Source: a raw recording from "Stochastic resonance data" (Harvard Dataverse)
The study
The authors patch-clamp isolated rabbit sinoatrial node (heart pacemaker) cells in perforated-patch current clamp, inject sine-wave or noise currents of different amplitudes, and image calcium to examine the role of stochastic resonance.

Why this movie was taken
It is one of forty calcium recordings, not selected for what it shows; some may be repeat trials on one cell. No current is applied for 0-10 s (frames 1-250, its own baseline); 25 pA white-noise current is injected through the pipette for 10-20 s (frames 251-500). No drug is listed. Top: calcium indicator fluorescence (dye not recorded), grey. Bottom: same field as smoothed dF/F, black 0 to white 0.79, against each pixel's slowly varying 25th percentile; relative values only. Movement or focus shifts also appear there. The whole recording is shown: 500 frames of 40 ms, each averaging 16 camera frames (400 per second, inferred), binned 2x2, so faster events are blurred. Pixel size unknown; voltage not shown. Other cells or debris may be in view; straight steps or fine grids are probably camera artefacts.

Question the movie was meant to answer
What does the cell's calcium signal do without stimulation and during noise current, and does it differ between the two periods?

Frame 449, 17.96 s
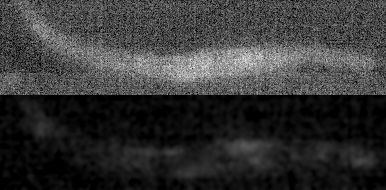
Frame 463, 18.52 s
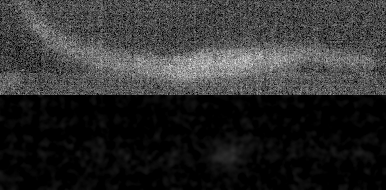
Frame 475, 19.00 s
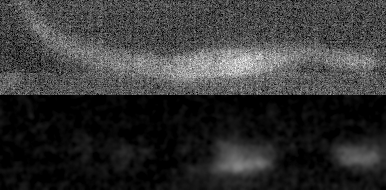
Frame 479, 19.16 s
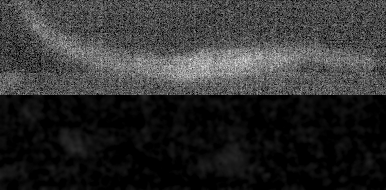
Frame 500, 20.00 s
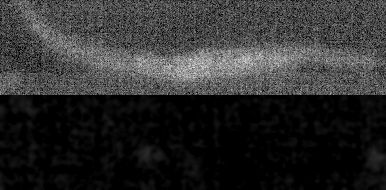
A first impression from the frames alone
The regions that release just before the third beat seem to be the ones that clear early and release strongly again afterwards. Seen: at 17.96 s the most distinct releases are in the outer curved arm, along an edge of the body's straighter-arm side, and at the thin end. At 18.28 s, during the beat's decay, the outer curved arm is nearly dark, the straighter-arm body and thin end are dimmer, and the curved-arm side of the body is still bright, with a fairly abrupt border between the two body halves. Large releases then appear in matching places: outer curved arm at 18.84 s, straighter-arm body and thin end at 19.00 s. The curved-arm side, only weakly active beforehand, stays bright longest and has no comparable release. Beats 1 and 2 had weaker, more diffuse preludes and look more even at 7.09 and 14.31 s. Inference: early release may partly deplete a region's store or inactivate its ryanodine receptors, so its share of the beat is smaller or shorter and it recovers first. The pre-beat pattern would then be carried into the next round of releases. Fixed regional differences in SERCA, exchanger or receptor density could give the same map. This is one beat.

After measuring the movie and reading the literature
Early-releasing cell regions contribute less to that beat
In three of four heart pacemaker cells that could be tested, patches that released calcium just before a beat rose less during it, most clearly in one cell; the idea that this also decides where calcium is released next did not hold up.

Part of the claim fails first. In 611 the thin end loses only about 7% of its beat and clears early after all three beats, and the small prelude predicts beat 3's deficit only marginally (p=0.04; 0.14 without the distal arm). The proposed carry-over to the next releases fails in all four recordings tested. Tests of mechanism cannot be run: there is no voltage or store-calcium signal.

What remains is real. A beat floods a pacemaker cell with calcium, often after small regional releases. In one of the three beats of 611, the outer arm (0.75) and the body right of its border (0.79) contributed less than in the other two beats, while the neighbouring body stayed at 0.98; the first two beats differ by only 0.91 to 1.08. Releases then appeared in the arm, that body region and the tip.

Recording 610 appears to show the same cell (image correlation 0.97), firing about twice a second with travelling releases before many beats. Strips just crossed by a wave stay visibly dim in the beat. With fixed regional differences and beat size removed, more prelude goes with a smaller local beat in 27 of 29 beats (r=-0.58, p=0.0005). This survives a later measuring window, the raw panel, spatial shifts and control for the previous beat, and holds before noise starts in 16 of 17 beats. In 606, 15 of 19 beats agree (-0.44); in 616, 36 of 42 (-0.36), though its late raw test fails; in 614, which has almost no preludes, 25 of 39, not significant in dF/F. That is three of four testable cells, two firmly; 588 was not testable.

Frame averaging (40 ms) blurs timing and could mix late prelude with upstroke, but that would make the relation more positive; the later window excludes most overlap. Smoothing and baseline division cannot explain agreement in the raw panel for 610 and 606. The display is itself derived from binned data, the original 400 Hz stack was not tested, and movement was not tracked.

Local store depletion or receptor refractoriness is the simplest inference. Fixed anatomy alone does not survive beat shuffling, but does account for the tip. Recurrent hot spots may explain why releases return to the same places.

Opened papers describe the reverse, the beat depleting the store and local releases returning after refilling (PMC5500000, PMC3695077). In the passages read, neither they nor the source relate regional prelude to regional beat size. What is left as new is that measurement in a few cells, a modest case of a known principle.

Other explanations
1. Fixed regional density of SERCA, exchanger or receptors: explains the tip, which clears first in 3 of 3 beats of 611, and a fixed map explains 37% of prelude variance in 610. Cannot by itself give the beat-shuffled relation in 610, 606, 616. About 15% as sole cause of beat 3.
2. Recurrent hot spots explain the post-beat match: supported by 610 pre vs post r=0.26, p=0.008 and 606 r=0.25, p=0.049; against, prelude to next prelude is ns in all four and post1 vs post3 in 611 is ns. About 50% for the post-beat part.
3. Movement or focus: likely contributes at the tip. Raw and dF/F agree in 610 and 606 and waves are visible, but movement was not tracked. Under 10% for 610, about 25% for 616, whose late raw test fails and whose field contains neighbours.
4. Processing artefact: baseline, smoothing, clipping. Clipping would understate beat 3's deficit. Raw signal agrees in 610 and 606. About 5% for 610.
5. Shorter preceding interval (about 4 vs 7 s) in beat 3: could lower a beat generally; regional selectivity would need regional recovery differences. About 15%.
6. Local calcium-current inactivation rather than store state: not separable.

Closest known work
Nearest opened: PMC5500000 (passages), rabbit and guinea-pig pacemaker cells, 2D camera, midline coordinates: local waves merge into the transient, and AP release depletes the local store and resets refilling. Same cells, events and logic. Difference: passages read do not relate a region's prelude to its share of the coming beat.
PMC3695077 (opened, passages): AP depletes the store en masse and interrupts local releases, which return after refilling; late releases merge into the transient and their timing tracks cycle length. No regional beat-size relation in passages read.
PMC13174630 (opened, passages): source study.
PMC5612473 (opened, no keyword match): guinea-pig local releases.
Not opened, search openings only: PMC5796647 (ventricular late sparks and refractoriness); PMC9067505, PMC9855423 (atrial alternans and release refractoriness).
Left as new: only the within-cell, beat-by-beat measurement that prelude predicts a smaller local beat in these pacemaker cells; the principle is known. Full texts were not read and the search covers openly licensed papers only.

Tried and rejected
All adverse or mixed results: frame-449 prelude vs deficit ordinary against other frames; cumulative release before beat 3 vs integral ns; beat 2 of 611 ns. 606 raw with dim end bins r=-0.04, p=0.73, and segment-centred-only r=-0.09, p=0.50; -0.38 raw appears only after a post-hoc restriction to bright bins. 616 raw late window ns; pre-noise ns in 606 and 616; 614 dF/F ns. 610 clear-time vs next latency -0.04 and beat integral vs latency -0.04, ns; prelude vs latency ns; beat integral vs post -0.21, p=0.017 (in favour, but lost as a carry-over once own prelude is controlled). 606 clear-time vs latency +0.29, p=0.003, and beat-integral vs latency +0.32, p=0.002 favour earlier release, but beat integral vs post -0.02, ns; 614 all post tests ns. 610 peak to next peak -0.25, p=0.011, and prelude to next peak +0.22, p=0.010 (+0.16, p=0.049), compatible with alternation, not found in 606, 614 or 616. 588: 4 supposed beats, r=+0.88 dF/F (ns) and +0.51 raw (p=0.0485), opposite sign; slow focus-like signal and a mask over debris, so treated as untestable. P values are uncorrected for the many tests.

